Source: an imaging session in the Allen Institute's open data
# The mouse all but stops reacting, but its visual interneurons keep reporting change

By the usual score, this mouse did nothing. It could earn water by licking whenever a picture changed, and it did so on 1 of 341 chances. Its legs tell another story. Running almost without pause, it braked hard when the picture changed, and over half an hour it gave up most of that reaction too. The inhibitory neurons of its primary visual cortex (V1) did not follow. They marked changes nearly as strongly at the end of the hour as at the start.

Between changes, these neurons did something else. More than half of them, and nearly four in five near the cortical surface, became active when the screen went blank. One of the eight pictures in particular, if it repeated for long enough, drove the same cells into a slow, delayed climb.

## The circuit and the experiment

Inhibitory interneurons control how strongly the excitatory cells of cortex answer their inputs. Parvalbumin (PV) cells inhibit cell bodies, and somatostatin (SST) cells inhibit dendrites. VIP cells mainly inhibit SST cells, which inhibit them in return. Layer 1, at the surface, holds further types, including neurogliaform cells, that sit among axons arriving from distant brain areas.

In this four-month-old male mouse, inhibitory neurons of all classes expressed the calcium indicator jGCaMP8s. The Allen Institute imaged eight planes in one patch of V1, from 40 to 308 µm deep, about 9.5 times a second. They yielded 621 cell bodies, after nine possible duplicates between planes were set aside. The class of each cell is unknown. Activity is given as the percentage change in fluorescence (ΔF/F).

For an hour, a natural picture flashed for 250 ms every 750 ms, with grey screen in the gaps. It was typically replaced after 12 flashes, 346 times in all. On 183 occasions a flash was left out. Five minutes of grey screen came before and after the task, and a short repeated film ended the session. The pictures were the protocol's second set, which the mouse had presumably met in an earlier session. It ran for 98% of the task, averaging 33 cm/s and covering about 1.2 km. Everything below therefore describes a running, almost unrewarded animal.

## A reaction fades while its sensory signal stays

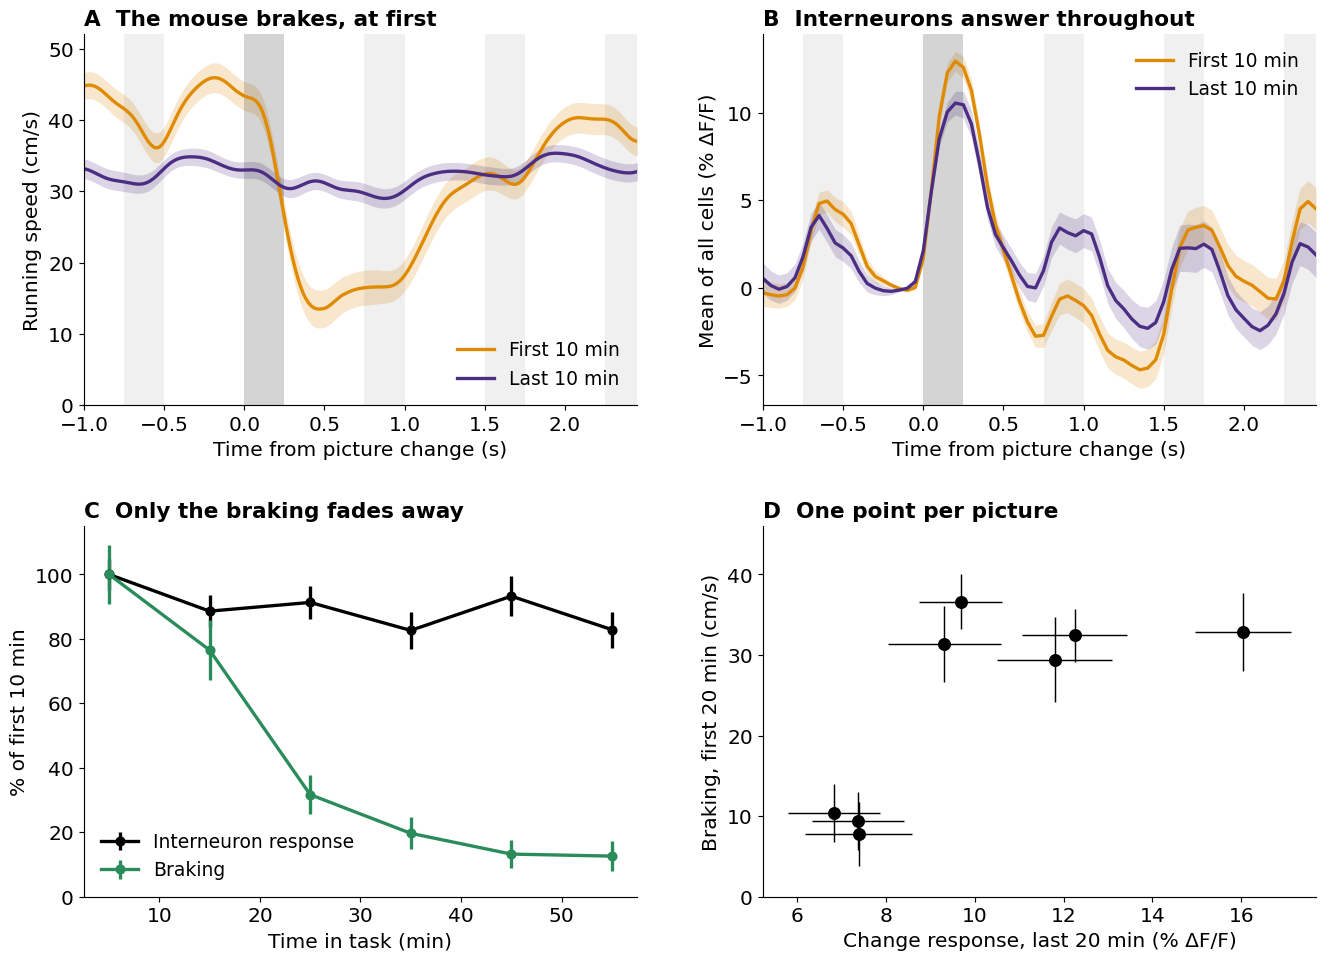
*Speed (A) and interneuron activity (B) around a change, their course over the hour (C), and their relation across pictures (D). Grey bands are flashes. Errors are standard errors across changes.*

**1. The mouse detected changes that it did not report by licking.** It began to brake about 150 ms after a new picture appeared and was slowest at about 450 ms. In the first ten minutes it lost 27 cm/s on average, whereas a repeated flash caused only a brief dip of about 7 cm/s. In that period it cut its speed by more than half at 64% of changes, against 5% of repeated flashes.

The braking then shrank to 21 and 9 cm/s in the next two ten-minute periods, and to a small but reliable 3 cm/s in the last. The mouse also ran more slowly later on, but that does not explain the loss. From starting speeds of 35–45 cm/s, it shed 30 cm/s in the first third of the session and 8 cm/s in the last third.

The braking could be an orienting reflex that habituates. Visually evoked movements of head-fixed mice are known to wane within minutes (Chaloner and Cooke, 2022, Frontiers in Cellular Neuroscience). It could also be the remnant of a learned response, since mice performing this task usually stop running to lick (Garrett and colleagues, 2020, eLife). Without reward, such a habit would die out. The sensor registered only 62 licks, and none just after five free rewards at the start. The mouse may have been uninterested in water, or the spout may have been badly placed.

**2. The interneurons kept signalling change.** They began to answer a flash after about 50 ms, well before the legs did. A changed picture raised their mean activity by 10.1%, against 3.7% for a repeat. Of the 621 cells, 480 (77%) responded reliably more to a picture when it was new, and only three responded less. The extra response was gone by the second flash.

While braking fell by 87% over the hour, the change response fell by 17%, from 11.3% to 9.3% ΔF/F. Even in the last ten minutes, the population pattern ranked a change above a repeat in 97% of comparisons, on trials not used to learn that pattern.

Braking did not produce this signal. On 54 changes when speed barely altered, the response was still 8.5%. On 85 repeated flashes when the mouse happened to brake hard, it was only 3.0%. Glow from the surrounding axons and dendrites, the neuropil, also rose at changes. Yet 371 cells still preferred changes when that glow was subtracted at full strength.

The probable source is adaptation. Excitatory inputs tuned to the repeated picture weaken, a new picture recruits fresh ones, and interneurons that pool many inputs register the difference. The much larger decline in behaviour probably arises in circuits that read V1, or in a parallel route such as the superior colliculus. V1's excitatory output was not recorded and could also have changed.

**3. The incoming picture predicted braking better than the cells' momentary state did.** The pictures fell into two sets. In the first twenty minutes, five of them slowed the mouse by 29–37 cm/s and three by only 8–10 cm/s. Those three also evoked the weakest change responses, about 7% against 9–16% (r = 0.73 across eight pictures), although the link was unreliable when only the excess over a repeat was counted (r = 0.49). The neural values come from the last twenty minutes, when braking had nearly ceased for most pictures, so they are unlikely to be its consequence. Some pictures probably deliver a stronger visual jolt to cortex and motor circuits alike.

From trial to trial the link was weak. With picture, time and starting speed accounted for, a larger change response went with slightly harder braking (r = 0.13). So did higher activity just before the change (r = 0.15, p ≈ 0.01), perhaps a mark of alertness. Each explains about 2% of the remaining variation. Mean activity gave no warning of self-started actions. It did not rise before 110 sharp slowdowns away from changes and omissions, or before the 17 isolated bouts of licking.

## Cells that prefer an empty screen

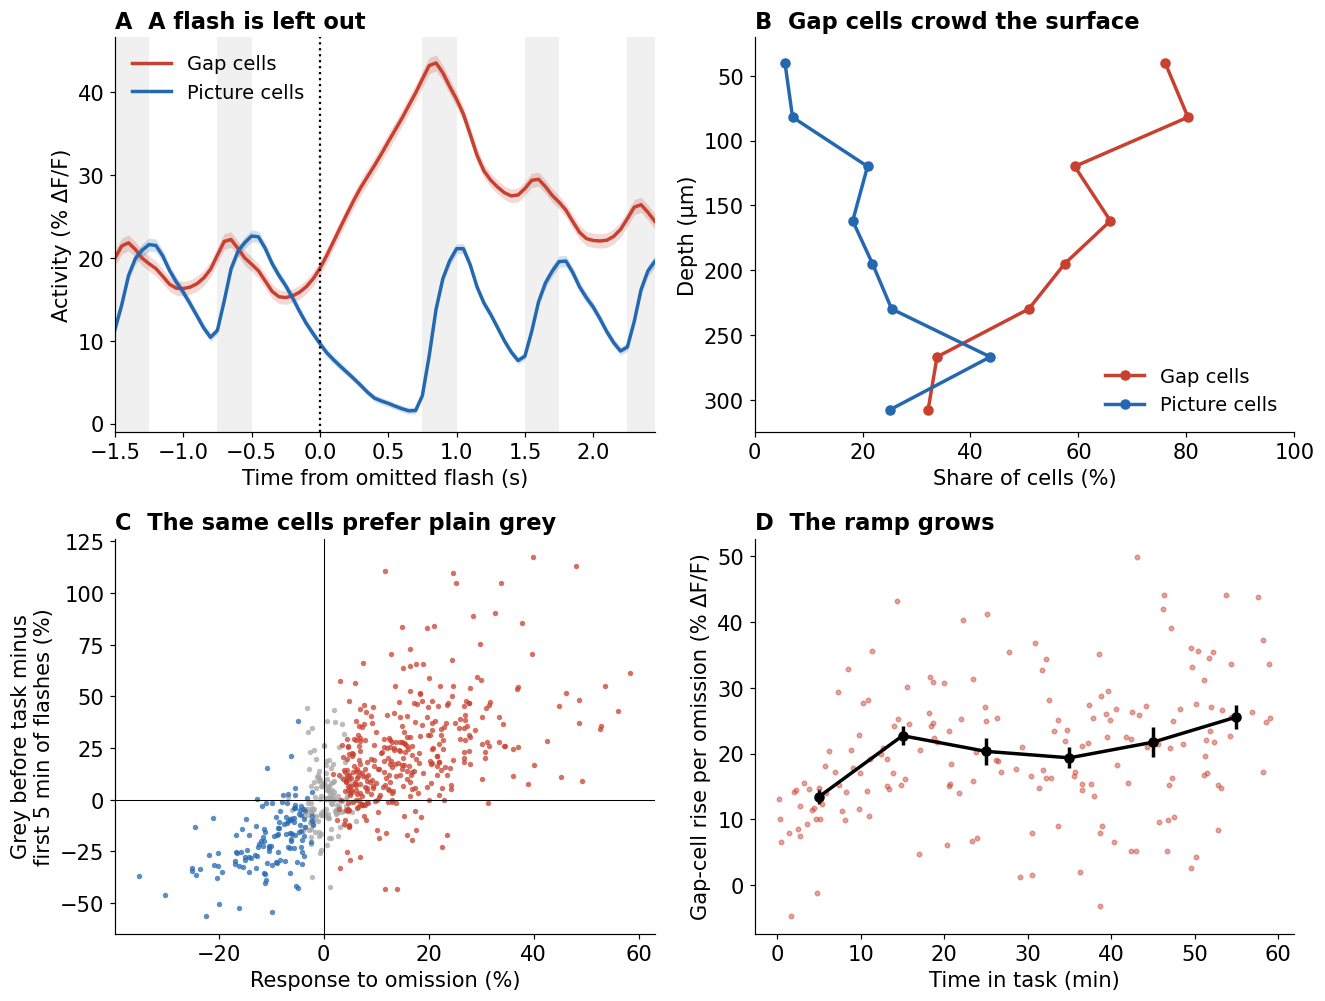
*The two groups around an omitted flash (A) and by depth (B). Each dot in C is a cell, scaled to its mean brightness during the task. Each dot in D is an omission.*

**4. Repeated pictures and gaps favoured different interneurons, arranged by depth.** When a flash was omitted, 353 cells (57%) climbed steadily, by 20% ΔF/F on average, until the next picture cut them off. Call them gap cells. Another 130 cells (21%), the picture cells, rose with each flash and sank through the omission. The groups are two ends of a continuum, but each cell's place on it was very stable (r = 0.98 between alternate omissions). Both answered a changed picture, the gap cells with about 7% and the picture cells with 16%.

Gap cells made up 78% of the cells at 40–82 µm and 33% of those at 267–308 µm. Picture cells went the other way, from 6% to 34%. The gradient held among cells of similar signal quality. The rise of the gap cells was plain with or without neuropil correction. The fall of the picture cells is probably just the fading of their last response, since firing inferred from their calcium signal was already low before the omission and went no lower. In half or more of them, the fall emerged only after the rising neuropil was subtracted.

VIP cells are known to ramp up during omissions of familiar pictures, and to be driven by the pictures when these are novel (Garrett and colleagues, 2020). The ramps here would fit a picture set that was already familiar, and they occurred with almost no reward being earned. But VIP cells are a minority in layer 1, where gap cells were commonest. Other superficial types probably ramp too. One candidate is the Sncg class, which visual stimuli uniformly suppress (Bugeon and colleagues, 2022, Nature). The picture cells are plausibly PV and SST cells.

**5. Gap cells preferred plain grey, but an omission drove them harder than steady grey did.** A response to a missing picture invites the label "prediction error". Two observations suggest that part of it is simpler.

First, the climb began before anything was missing. In 92% of gap cells, average activity was already rising late in the ordinary gap, starting about 300 ms after the picture went off. An omission let that rise continue.

Second, gap cells were already highly active on the grey screen before the day's first flash. In 85% of them, activity there exceeded that in the first five minutes of flashes. The stronger a cell's preference for grey, the larger its omission response (rank correlation 0.74 across all cells). Fading of the indicator does not explain this, because 86% rose again when grey returned after the task. The median gap cell sat 22% above its task average on the first grey screen and 13% above on the second. The film, which has no gaps, held it 15% below after the first showing.

Pictures therefore seem to hold these cells down, and a blank lets them recover. VIP cells are known to be suppressed by high contrast, which drives their SST rivals (Millman and colleagues, 2020, eLife). Inhibition from the picture cells is one possible cause here, though no connection was measured.

Yet the cells did more than return to their grey-screen state. The median gap cell ended an omission 15% above its task average, near its level on grey, but it was still climbing by about 20 points a second when the next picture arrived. In the last ten minutes, its inferred firing during omissions was nearly twice that on the steady grey that followed, at the same running speed. When the flashes ended for good, the cells went on rising, to 43% above their task average, although this was a single event and followed the unusual picture described below.

The ramp also grew, from 13% ΔF/F in the first ten minutes to 23% in the next ten and about 25% in the last. It grew in 91% of gap cells, and running speed did not account for the growth. A rebound that strengthens with prolonged suppression would fit, and so would growing familiarity with the pictures or a growing expectation of their rhythm. One session with one fixed flash interval cannot separate these.

## What the last few seconds leave behind

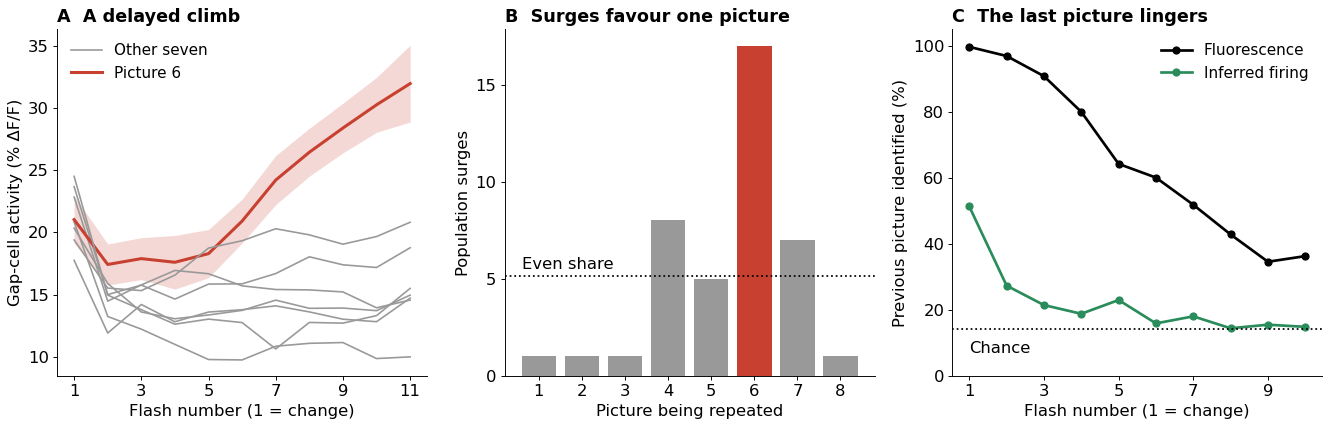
*Gap-cell activity through a run of each picture (A), the pictures during which slow population surges peaked (B), and how well activity reveals the previous picture (C). Picture numbers are arbitrary.*

**6. One picture set off a large, delayed climb in the gap cells.** Under most pictures, gap cells settled by the second flash and stayed level. Under picture 6 they also stayed level at first, near 18% ΔF/F, for about three seconds. Then they began to rise, reaching 32% by the eleventh flash, although the same picture was simply repeating.

From the second and third flashes to the eighth through eleventh, they gained 11 percentage points, while the picture cells gained less than 2. The climb occurred in 33 of 40 runs and was similar in the two halves of the session. Firing inferred from the calcium signal rose by about two-thirds, so it was more than indicator piling up. The mouse ran at an ordinary 36 cm/s. Picture 7 produced a smaller climb of 5 points, in 32 of 42 runs, and the other six gave between about −2 and +2.

The climb was large enough to shape the whole population's activity. Of the hour's 41 largest slow surges, those lasting seconds, 17 peaked during picture 6, which occupied 13% of the time (p < 0.001 against time-shifted sequences). Surges far from any omission showed the same bias.

Pictures 6 and 7 were among the three that evoked weak change responses and little braking. One guess is that they drive the suppressing pathway weakly, and that adaptation eventually lets the gap cells escape. Mutual inhibition between two groups could turn a gradual weakening into a delayed takeover. Against this, the picture cells as a group did not fall during the climb under picture 6. The picture might instead provoke a slow change in arousal or gaze. Either way, these cells' apparent picture preference depends on how long the picture has been repeating.

**7. The previous picture left a long trace, probably mostly in calcium.** The population identified the current picture almost perfectly. It also revealed the preceding one, on 80% of held-out trials at the fourth flash after a change and 43% at the eighth, more than five seconds on. Chance was about 14%, and the next picture could not be predicted.

This looks like a memory, but the trace was a fading copy of the old activity pattern, halving in about 1.5 seconds. Inferred firing identified the old picture on 51% of trials at the change and 27% one flash later, and was near chance by the sixth flash. Slow clearance of calcium is the simplest explanation, although the firing estimates are noisy enough to hide a weak persistent signal. The length of the preceding run, from 10 to 42 flashes, made no difference to the next change response. Whatever adaptation underlies that response appears to be complete within ten flashes.

## Running, and a state that running does not reveal

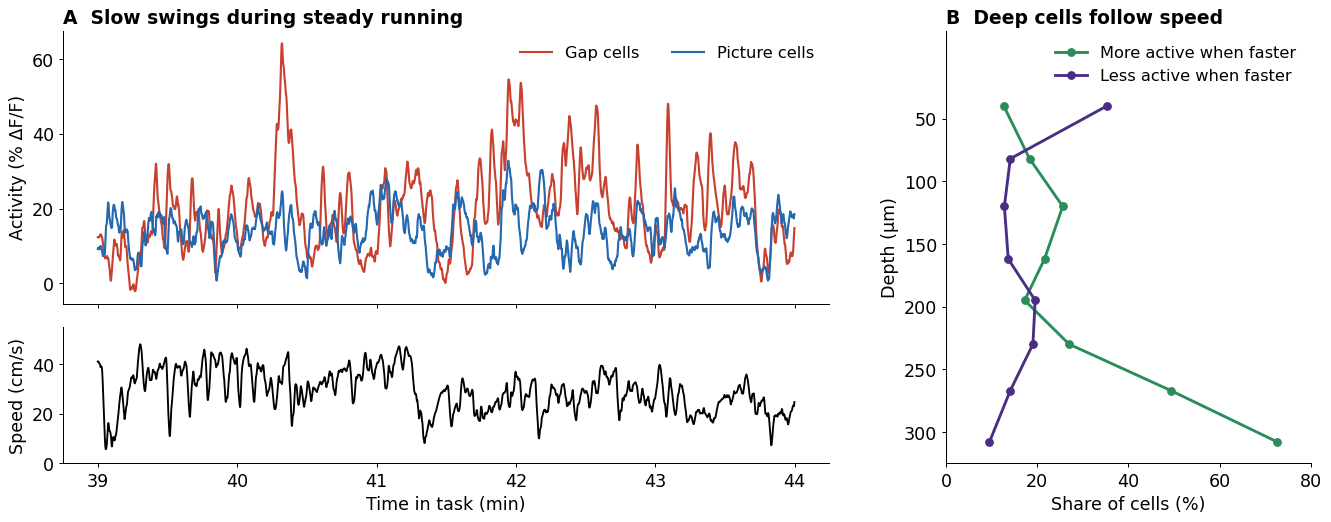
*Five minutes of activity and running, including responses to the stimuli (A), and the share of cells reliably related to speed at each depth (B).*

**8. Speed modulated deep cells, but the largest shared fluctuation ignored it.** With the stimulus accounted for, 191 cells (31%) were more active when the mouse ran faster and 105 (17%) were less active. These preferences held across the two halves of the task (r = 0.87). They were mostly small, explaining under 1% of the median cell's variation.

Cells that rose with speed made up 62% of the two deepest planes and 15% of the two shallowest. The most strongly modulated followed speed by 200–300 ms, as expected of a calcium response and not of tissue movement. Cells that fell with speed were commonest at the very surface. They showed no such clean delay, so movement remains possible there.

Gap cells as a group were indifferent to speed, with about a fifth rising and a fifth falling. That is unexpected if many are VIP cells, known for their activation by locomotion. But that effect is usually measured between rest and running, and this mouse hardly rested. The drive may already have been saturated.

The population still swung up and down together over several seconds. One shared fluctuation carried 20% of the activity left unexplained by the stimulus, five times more than the next largest pattern, and 96% of cells moved with it. Gap cells and picture cells, opposed during omissions, rose and fell together on this slower scale (r = 0.56). The fluctuation was unrelated to speed (r = 0.03). A common input such as acetylcholine or noradrenaline is a reasonable guess. The neuropil shared the swings, and no pupil record was available, so neither their link to arousal nor a contribution from blood flow could be tested.

## What this session adds

In this one mouse, the inhibitory population carried three signals at once. A brief burst in most cells marked a new picture. A balance between superficial gap cells and deeper picture cells followed whether the screen was filled or empty, and under one picture especially it shifted over seconds. A slow fluctuation of unknown origin moved both groups together. None of the three needed the mouse to be earning water, and the change signal stayed strong long after most of the animal's visible reaction had gone.

